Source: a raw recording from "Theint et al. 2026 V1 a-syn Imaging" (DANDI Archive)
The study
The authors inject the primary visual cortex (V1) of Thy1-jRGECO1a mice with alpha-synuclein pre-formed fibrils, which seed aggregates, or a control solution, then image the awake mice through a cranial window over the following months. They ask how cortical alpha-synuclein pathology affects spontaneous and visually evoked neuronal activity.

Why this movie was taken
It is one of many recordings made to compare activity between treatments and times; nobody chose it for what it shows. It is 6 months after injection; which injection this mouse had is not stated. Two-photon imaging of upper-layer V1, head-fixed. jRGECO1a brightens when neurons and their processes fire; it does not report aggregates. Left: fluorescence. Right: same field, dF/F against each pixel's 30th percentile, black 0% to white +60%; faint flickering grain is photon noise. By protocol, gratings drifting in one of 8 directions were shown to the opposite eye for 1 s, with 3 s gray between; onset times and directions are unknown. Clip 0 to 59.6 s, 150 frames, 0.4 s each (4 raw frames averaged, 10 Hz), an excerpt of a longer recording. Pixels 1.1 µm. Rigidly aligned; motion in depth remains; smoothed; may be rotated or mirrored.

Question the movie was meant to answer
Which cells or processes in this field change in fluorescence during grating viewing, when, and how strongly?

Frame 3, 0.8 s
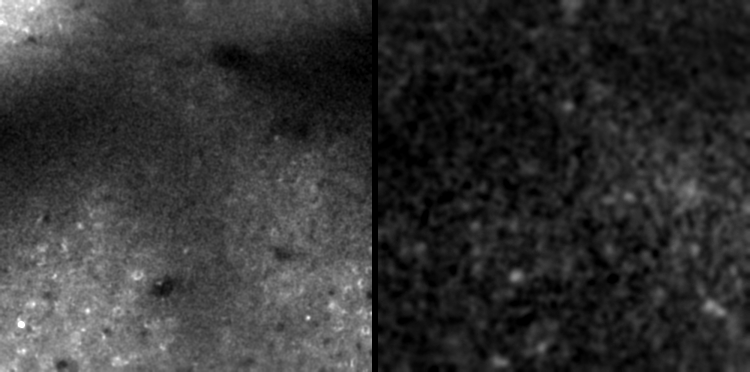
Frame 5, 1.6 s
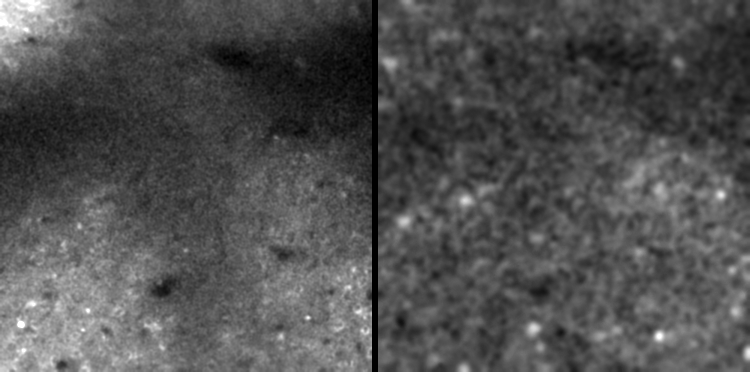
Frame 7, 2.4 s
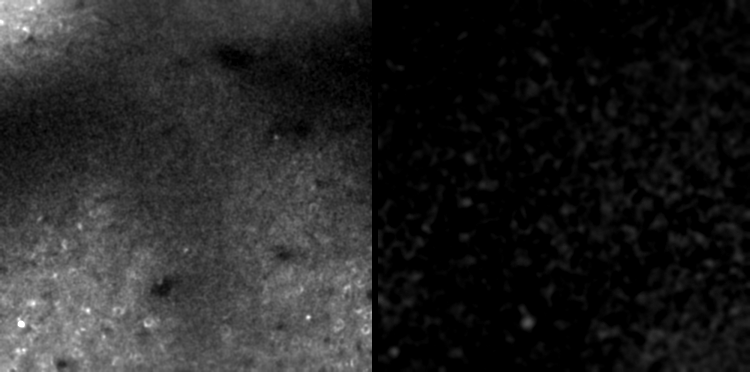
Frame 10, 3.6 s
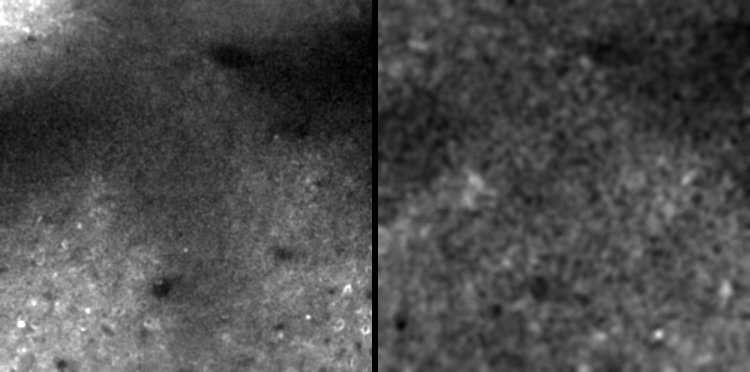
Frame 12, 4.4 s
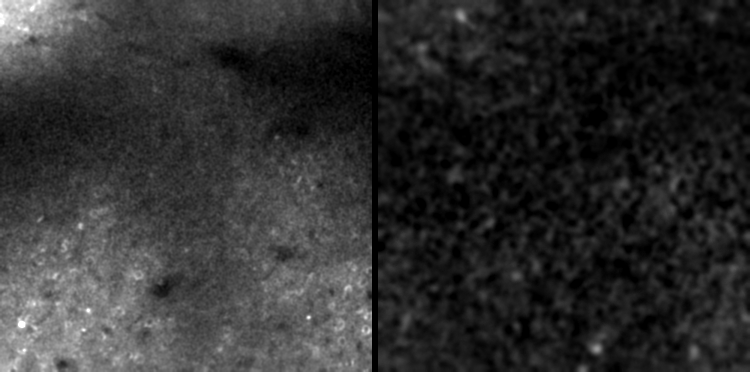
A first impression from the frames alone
All noted events of the soma nearest the gap fall in two adjacent slots of a 16 s cycle, including an unreported event at 4.4-4.8 s. Seen: the soma is raised at 0.8, faintly at 4.4, moderately at 4.8, then at 20.0-20.8, 32.4-33.2 and 51.6-52.8 s. The 4.4-4.8 s event is not in the notes. Folded at 16 s, every event lies in roughly the first 5 s, that is, two neighbouring 4 s slots. Inference: this is what a cell tuned between two neighbouring orientations would do if direction steps in angular order. It would turn the 32 s repeat into a guess about stimulus order, which the movie was not expected to reveal. The cell misses some eligible slots (near 16, 36 and 48 s), so with few events chance clustering remains possible.

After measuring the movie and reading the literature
Grating order repeats; one neuron's rhythm proves little
A visual-cortex neuron did brighten five times, always in the first five seconds of a 16-second cycle, but that alone could easily be luck; many cells together indicate that the eight moving-stripe pictures came in the same order every 32 seconds in four of five recordings, and, in this one mouse, that pictures 16 seconds apart probably shared a stripe orientation.

The stimulus log is missing, so no direction can be assigned, and the reader's adjacent-slot prediction was not borne out. What remains is narrower than the original claim.

The soma above and left of the lower dark gap behaves as described. Its five events peak at 0.8, 4.8, 20.4, 32.8 and 52.4 s. The overlooked 4.4-4.8 s event is real: the ring is visible, and nearby steady puncta do not change at any of the five peaks.

The 16 s fold is weak evidence. The events use three of eight slots, and three random slots fall into two adjacent 16 s bins 29% of the time; the two slots that repeat do so 71% of the time. Slot 1 did not repeat at 36.8 s and slot 4 was silent twice. One cell in fewer than two cycles cannot reveal the order.

The population says more. In four of five grating movies, activity patterns recur at 32.0 s, with 26 of 28 trial pairs positive, and no permutation as strong. The effect is absent half a cycle off phase and in the one spontaneous movie, processed identically. The gratings in those four movies were therefore almost certainly replayed in a fixed order. Mouse 15 shows no such repeat.

In three of three movies of mouse 899, slots 16 s apart are more alike than slots 8 s apart (p about 0.003 each). Assuming one shared arbitrary order, the joint result has p 1/315, the smallest possible. This fits opposite directions, sharing an orientation, four slots apart; superficial V1 cells are known to respond to the opposite direction. It is inference. In the main movie the contrast with adjacent slots is not secure and disappears without the ten strongest sites. The best slot pairing is all-opposite in only one of three movies. Mouse 1019 has a different structure, so the claim covers mouse 899 only.

Adjacent slots are not especially alike, and single cells do not share them more than chance, although those counts are small and depend on threshold. The focal cell's two repeated slots are three apart. A 135-degree step or adaptation could explain this; neither was tested.

The nearest opened paper used the same mouse line with known gratings. The source paper could not be opened, and the record does not state the order. This is ordinary orientation tuning under a repeated list, useful mainly to those reusing the files.

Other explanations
1. Chance clustering of an arbitrary two- or three-slot preference: not excluded for the focal cell (29-71%); about 45% for its pattern. For mouse 899's population pattern, an arbitrary order: about 20%. 2. 45-degree angular steps: predicts similar opposite slots (seen in 3 of 3 movies of mouse 899) and, if nearby directions are shared, raised distance 1 (not seen: p 0.40, 0.72, 0.50). Distance 1 does exceed distance 2 in those three, bootstrap intervals above zero, as a 45-degree orientation difference would. 3. 135-degree steps: the same orientation distances; distance 3 is raised in 222 (p 0.046) and 703 (p 0.002), not in main (0.088) or 216 (0.58). Not separable from 2 here. 4. Adaptation by the previous grating lowering distance 1: untested. 5. Reshuffling every block: contradicted in 4 of 5 grating movies; possible in 791. 6. Another order in mouse 1019: distance 3 high, distance 4 low, 0 of 8 slots with the opposite slot as best partner. 7. Focus or motion: disfavoured, as the puncta stay steady; depth motion not measured directly, and frame similarity at 32.8 s was low (0.789; mean 0.828, sd 0.015). 8. Spontaneous firing for the unrepeated 4.8 s event: open. 9. Image processing: 4-frame averaging, alignment, smoothing and a per-pixel baseline cannot make cell-specific 32 s repeats, which are absent from identically processed spontaneous data. The 59.6 s excerpt allows fewer than two cycles, so chance for one cell is inflated and each slot repeats at most once. Up to 11.6% of pixels near the soma saturate, lowering amplitudes, not moving times.

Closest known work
Nearest opened: PMC6181368 (read in part): same Thy1-jRGECO1a line, V1, gratings in 8 directions, tuned somatic transients. Differs: directions known, nothing inferred about order. PMC7092962 (read in part): superficial mouse V1 cells respond more to the opposite direction than deeper cells do, which supports similarity of opposite directions; known stimuli. PMC3662720 (abstract opening only): adaptation shifts preferred orientation in mouse V1, with 12 min adaptation under anaesthesia. Left as new: only the undocumented repeat in these deposited files, not biology.

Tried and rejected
Against the reading: (a) in the main movie, distance 4 does not clearly exceed distance 1 (bootstrap -0.017 to 0.116), and without the 10 strongest sites they are equal (-0.065 versus -0.072), although both stay above distance 2 (-0.132). (b) All-opposite pairing is the best of the 105 pairings only in 216; it is second in 222 and not in the top three of main. (c) Distance 2 is also lowest in 791, which shows no 32 s repeat (p 0.995), so low distance 2 alone is not proof of tuning. (d) Adjacent distance is highest in the spontaneous movie and in most off-phase controls: slow drift raises it, so its absence in-phase is conservative. (e) Single-cell slot pairs depend on threshold: at z>2 in mouse 899, distance 1 is 11 versus 13.4 expected (6 versus 5.2 in 216) and distance 4 is 15 versus 6.7 (p 0.012); at z>2.5 distance 4 is 5 versus 2.3 (p 0.09). The four-movie adjacent deficit (2 versus 6.9, p 0.028 at z>2.5; 11 versus 16.8, p 0.10 at z>2) is uncorrected for several thresholds. (f) The nearest neighbour of a trial is its 32 s partner in 8, 14, 7, 10 and 0 of 15 trials (main, 222, 216, 703, 791). (g) 222's estimated stimulus period is 4.08 s, others 3.98-4.01. (h) Mouse 1019 and mouse 15 do not show the 16 s structure.

